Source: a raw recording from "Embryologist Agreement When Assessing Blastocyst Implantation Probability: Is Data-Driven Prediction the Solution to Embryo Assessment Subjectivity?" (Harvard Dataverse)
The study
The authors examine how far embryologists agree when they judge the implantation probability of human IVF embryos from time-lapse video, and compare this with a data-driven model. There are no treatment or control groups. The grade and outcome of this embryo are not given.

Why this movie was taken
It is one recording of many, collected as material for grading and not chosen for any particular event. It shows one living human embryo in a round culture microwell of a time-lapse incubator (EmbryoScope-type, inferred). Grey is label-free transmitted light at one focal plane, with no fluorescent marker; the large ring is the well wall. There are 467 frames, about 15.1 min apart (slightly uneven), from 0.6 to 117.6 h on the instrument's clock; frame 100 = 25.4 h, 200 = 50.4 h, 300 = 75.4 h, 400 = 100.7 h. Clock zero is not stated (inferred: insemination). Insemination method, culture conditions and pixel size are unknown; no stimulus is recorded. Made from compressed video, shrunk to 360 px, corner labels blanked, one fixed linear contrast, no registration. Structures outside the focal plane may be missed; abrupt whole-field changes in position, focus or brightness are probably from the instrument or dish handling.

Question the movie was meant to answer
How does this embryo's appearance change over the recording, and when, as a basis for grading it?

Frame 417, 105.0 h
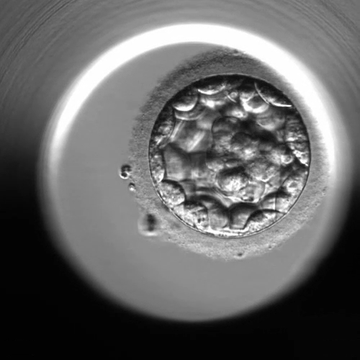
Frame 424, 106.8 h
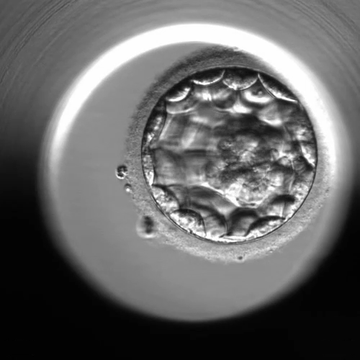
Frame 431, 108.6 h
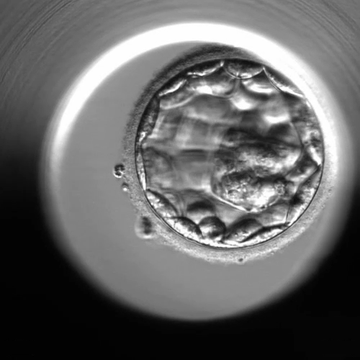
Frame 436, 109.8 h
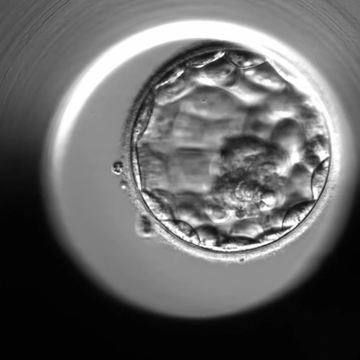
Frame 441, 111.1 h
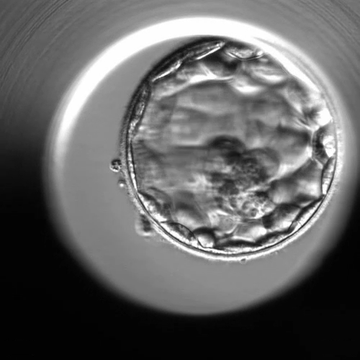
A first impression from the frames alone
Refilling after the collapse is about twice as fast as the first inflation. Chaining the width changes in the notes, with a near-spherical embryo assumed, the first inflation (105.0-113.1 h) adds roughly 0.06-0.1 of peak volume per hour. After the minimum at 114.8 h, the embryo regains roughly 0.12-0.19 of peak volume per hour and reaches its old size by about 117 h. Sodium pumping by trophectoderm is established from mouse; the rate difference is my calculation. Possible explanations are solute retained in the cavity, low back-pressure from a slack wall and zona, or faster pumping in stretched cells. The notes call recovery prompt but do not compare the rates.

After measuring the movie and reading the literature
One blastocyst swelled faster after its collapse
In one human blastocyst, the outline seen from above regrew after a sudden collapse about twice as fast as it had first grown through the same sizes, but a similar speed-up followed only two of four clear collapses in the two embryos that showed them.

Embryo height, pressure, leak and pumping were not measured, and no equal-age embryo without collapse was compared. What follows is about apparent volume in one embryo, with cause untested.

A blastocyst swells because the trophectoderm moves salt and then water into a cavity (established; restated in PMC6993169). The first reader claimed that this embryo refilled about twice as fast as it first inflated. In 1 of 1 collapse here, it did so in outline. Radius rose from 81.8 px at 105.0 h to 109.9 at 113.1 h, fell to 92.2 by about 114.6 h and reached 114.3 at the end. With volume as radius cubed, the embryo gained 0.07-0.08 peak volumes per hour through the matched range at first and 0.16-0.17 after collapse; bin ratios are 1.8-2.4. Kymographs show the steeper return.

Several measurements cut against a simple reading. Against the last two hours before collapse the ratio is only 1.7-1.9. The middle bin is inflated by a tracking jump. The zona was thicker at most equal widths during refilling, so the states were not identical. The well edge shifts and does not return, so focal plane or height changed; part of a protrusion lies outside the frame. The single-plane view could therefore have produced part of the excess; a 4 px error would leave 1.86.

Growth did not slow on passing the old size (0.21-0.23 per hour over four frames). That argues against retained solute or a slack wall as the main cause. A lasting rise in net filling fits better, but simple ageing or an earlier leak fit too.

Elsewhere the count is mixed. RTQO_777 speeds up at matched size after 1 of 3 collapses: 0.033 to 0.077 per hour after the first. After the second and third, rates of 0.149 and 0.180 match the 0.173 before the second, although small bins for the second conflict. Overall this is 2 of 4 clear collapses in two embryos. DYUM_571 shrank slightly at herniation and then grew slowly.

Quick recovery is known. The nearest paper opened, PMC11247853, reports 25% shrinkage and 1.0 h recovery for the first late collapse in human blastocysts. PMC8933899 measures expansion rate but leaves collapses for later. What remains new is the matched-size comparison in one embryo. The source paper could not be opened; the record mentions nothing like this.

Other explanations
1. Retained solute or transient slack wall (first reader): predicts slowing near the old size. Not seen: 0.159/h early, 0.200 late, 0.21-0.23 beyond. The higher rate in the first frames could still contain some. 0.15 as main cause.
2. Age-related acceleration without any role for collapse: for, 0.087-0.096/h already in the last 2 h before collapse, RTQO's steady acceleration between collapses 1 and 2, and no gain after collapses 2-3. Against, DYUM without full collapse is only 0.105/h late versus 0.098 early (weaker late fits). 0.3 alone; overlaps with the preferred cause.
3. Growth before collapse already slowed by a leak: RTQO plateau 0.057 then 0.18/h fits; leak not visible. 0.2; overlaps too.
4. Projection artefact: width read at one shifting plane, height unknown, protrusion uncounted, late upper-right edge blurred. For: well-edge shift and thicker zona in refill at matched width. Against: sharp bottom and side edges in kymographs and error margin. 0.2 that it explains most of the excess.
5. Cell rounding: whole-embryo outline was measured, so rounding alone should not enlarge it; cell swelling unresolved. Low.

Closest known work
Nearest, opened by passages: PMC11247853. 3288 human blastocysts, AI-measured collapse; first collapse after full blastocyst shrinks 25.0% and recovers in 1.0 +/- 5.8 h; most re-expand within 3 h; leak then closing gaps proposed. Same: quick recovery on the same time scale. Left as new: only a within-embryo comparison with first expansion at matched size, in one embryo.
PMC8933899 (opened): hourly human blastocoel area and expansion rate; collapse left for future work; growth continued through herniation.
PMC6334947 (opened): thawed human blastocysts; re-expansion rate tracks trophectoderm cell number; contractions recorded.
PMC9736480 (opened): re-expansion speed after warming; different trigger.
PMC6773445 (opened): punctured zebrafish ear; abstract says pressure inhibits fluid transport. Closest mechanism, different organ.
PMC10546075 and PMC6993169 (opened): collapse and prognosis; mechanism unclear. PMC11595650 (opened): expansion and zona thinning.
PMC12043133 (not opened; abstract): sodium dynamics and mouse blastocyst area.

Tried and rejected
Unanchored edge tracking followed inner cell outlines; discarded. First anchored fit jumped at frames 437-441 and 455-463; replaced by a smooth-prior refit, which still jumps at 436-441. Phase-correlation drift estimate rejected because it missed a visible well-edge shift. Zona thickness as a height check was not conclusive: thicker in refill at most matched widths up to 104 px, threshold-dependent, and failing at frame 467. RTQO single frames scatter by 2-4 px (frames 344, 352), so only multi-frame slopes are used; short bins there still conflict.

